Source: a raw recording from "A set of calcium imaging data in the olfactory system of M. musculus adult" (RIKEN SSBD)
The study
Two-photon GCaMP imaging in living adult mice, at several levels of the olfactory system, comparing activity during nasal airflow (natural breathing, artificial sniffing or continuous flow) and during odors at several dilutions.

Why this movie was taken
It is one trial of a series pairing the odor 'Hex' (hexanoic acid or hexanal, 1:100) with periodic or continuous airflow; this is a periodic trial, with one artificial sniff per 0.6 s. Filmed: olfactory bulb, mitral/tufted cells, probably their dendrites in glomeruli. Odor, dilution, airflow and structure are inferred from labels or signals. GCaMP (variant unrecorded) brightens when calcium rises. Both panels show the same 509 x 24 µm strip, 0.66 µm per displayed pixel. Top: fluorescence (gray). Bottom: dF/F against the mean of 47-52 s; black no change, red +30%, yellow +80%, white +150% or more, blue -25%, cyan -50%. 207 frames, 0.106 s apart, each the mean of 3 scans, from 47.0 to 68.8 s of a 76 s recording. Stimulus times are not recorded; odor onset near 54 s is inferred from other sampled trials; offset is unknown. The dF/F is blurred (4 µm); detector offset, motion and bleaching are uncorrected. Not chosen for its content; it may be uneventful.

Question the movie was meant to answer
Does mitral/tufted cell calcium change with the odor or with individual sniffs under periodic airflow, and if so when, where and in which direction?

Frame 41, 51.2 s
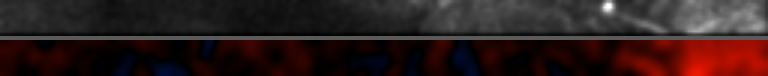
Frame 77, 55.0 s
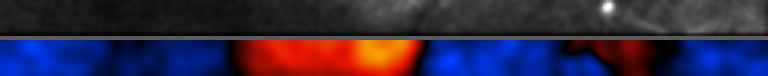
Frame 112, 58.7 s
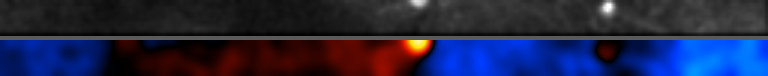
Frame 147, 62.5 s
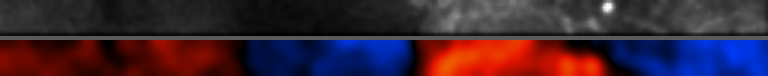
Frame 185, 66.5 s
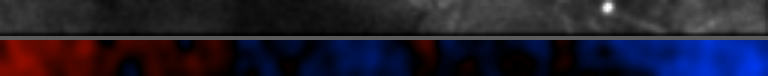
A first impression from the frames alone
One recruited glomerular territory weakens while its neighbour turns from weak and mostly lowered to strongly excited. Seen: in the early odor frames (55.0, 55.7 and 56.3 s) the farther stretch is below its reference while the nearer one is above. By 57.6, 59.4 and 60.0 s the farther stretch is clearly excited and nearly matches the dimmer part of the nearer one. The notes measure nearer peaks falling by about 30% and farther peaks growing by about a third. A single change in odor concentration would move both the same way. Inference: the output pattern for a fixed odor is being rewritten within about 3 s, through presynaptic depression of a high-affinity input, facilitation or relief from early inhibition of a weaker one, or gradual odor build-up in the nose that favours low-affinity receptors while the high-affinity ones adapt.

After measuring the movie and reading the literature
One odor-driven patch fades while its neighbor grows
During a train of repeated odor pulses, in both periodic-airflow trials of one mouse olfactory bulb field, the strongly responding patch lost roughly a quarter of its peak calcium response while the weaker patch beside it gained roughly a third to a half, but the apparent switch of the weaker patch from lowered to excited came from still frames caught at different moments of each pulse.

The question was whether two odor-recruited stretches of olfactory bulb really change in opposite directions during one odor train, or whether still frames made it look so. Some of each. The cause could not be tested: there is no odor, airflow or sensory-input recording, and only one field.

The odor arrives as bursts about 0.605 s apart. After decoding the dF/F colours, the farther stretch is excited from the first burst, +30% at 54.63 s, and dips about 11% below its reference after bursts both early and late. The early stills fall in the falling or trough part of the cycle, most late ones on the rise or peak, and two late ones again show it lowered. So 'mostly lowered to strongly excited' is a sampling effect.

Underneath is a smaller trend, seen in 2 of 2 periodic trials. From bursts 1-2 to 8-9 the farther peaks grow 32-45% and the nearer ones fall 21-30%. In each trial all 10 bins of the farther stretch rise and all 12 of the nearer fall, though blur makes bins dependent. A free-period fit from burst 2 supports both signs, and a constant signal sampled at the same times does not produce them. Three results cut against it. Fitted from burst 1, the nearer amplitude slope is not significant. Subtracting a suppressed patch reduces the farther growth to below 2 SE from burst 2, while subtracting the left edge does not. And a small focus change is not excluded. By the end of the main trial the dim part of the nearer stretch and the farther stretch peak almost equally, so the contrast between them is largely lost; the brighter part stays ahead.

Under continuous airflow, with odor still pulsed, both trends are weak in 2 of 2 trials: the dim nearer stretch falls 9%, and the farther one grows mostly between bursts 1 and 2.

The simplest biology is glomerulus-specific short-term dynamics, already published: at high concentration the most sensitive glomerulus adapts while neighbors facilitate, and glutamate input and mitral/tufted calcium follow each other. Output can also adapt more than input. That the drive to the dendrites already carries this change is my inference; presynaptic depression, release from inhibition and odor build-up remain open.

What is left as possibly new is the dependence on airflow pattern, from two trials per condition, recorded in blocks. The source paper was not available and may already report it.

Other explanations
1. Aliasing of stills. Explains the claimed 'lowered to excited' change almost fully (about 95%). Does not explain the opposite trends (null).

2. Motion, focus or bleaching. The bright cell shifts by about 0.6-1.0 displayed pixel (up to about 0.7 µm) between early and late odor; its intensity rises 16-23%, from activity or a small focus change. Bleaching cannot raise F. About 7%.

3. Recovery of a dark or suppressed surround raising F. Left-edge subtraction leaves the F trend; subtracting x 450-550 reduces it to 1.9 and 1.4 SE from burst 2. That patch has its own airflow rhythm, so it is an imperfect control. F troughs do not rise. Contributor: about 25%; sole cause: about 10%.

4. Release of F from inhibition by the nearer stretch. Fits opposite signs; but in continuous trials F still grows from burst 1 to 2 while nearer peaks also rise. About 15%.

5. Odor build-up in the nose or line with adaptation of the sensitive receptor. No concentration record; cannot be separated from bulb mechanisms. About 20%.

6. Optical spill-over or display blur. Would make F fall together with N; the opposite is seen. About 2%.

7. Averaging or excerpting. Each frame averages 3 scans at 0.106 s, which blunts F's narrow peaks and makes single-frame peaks wobble with phase; the free-period fit and null address this. The 47-52 s reference scales all bursts equally and cannot create a trend. Detector offset makes the dF/F percentages of dim F uncertain in size but not sign: gray-panel differences also move oppositely (F 43.7 to 63.0, Ndim 80.5 to 56.9 in Per27; 55.5 to 74.0 and 97.0 to 69.4 in Per28).

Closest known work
Nearest: PMC8059884 (Moran et al. 2021, passages opened). Same: successive inhalations give adapting, facilitating and suppressive glomerular signals; its Fig. 5E caption says that at high concentration the most sensitive glomerulus adapts while others in the same field facilitate; mitral/tufted calcium follows glutamate. Different: other odors, mainly a glutamate sensor; the passages read do not compare periodic with continuous airflow. Left as new: only the weaker trends under continuous airflow, in one field.

PMC8474650 (2021, passages opened). Same: output adapts more than sensory input, with glomerulus-specific diversity including polarity switches. Different: 3 s presentations 6 s apart.

PMC6397952 (2019, passages opened). Same: states that sniff-by-sniff concentration representation depends on adaptation. Different: unit recordings, concentration steps.

PMC4585128 (abstract opening only, not opened). Habituation after 30 s odor, attributed in its title to reduced peripheral input; different time scale.

PMC11908152 (abstract opening only, not opened). Heterogeneous concentration responses of mitral/tufted glomeruli; not burst dynamics.

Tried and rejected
A fixed-period template (0.614 s) mistimed late bursts; replaced by a free-period fit. Percentages for x 375-400 rejected because 47-99% of pixels clip in the worst frame, and Nmid rejected for the airflow comparison because up to 44% clip there. Gray-panel percentages rejected because of its contrast offset; only the sign of its differences is used. The continuous trials could not serve as a no-pulse control because odor is still pulsed. My first draft said the rank order of the stretches never changes; that is true for Nmid but Ndim and F become nearly equal late in Per27 (peak difference -0.36 to about 0; F exceeds Ndim in 3 of 53 odor frames), so I withdrew it.

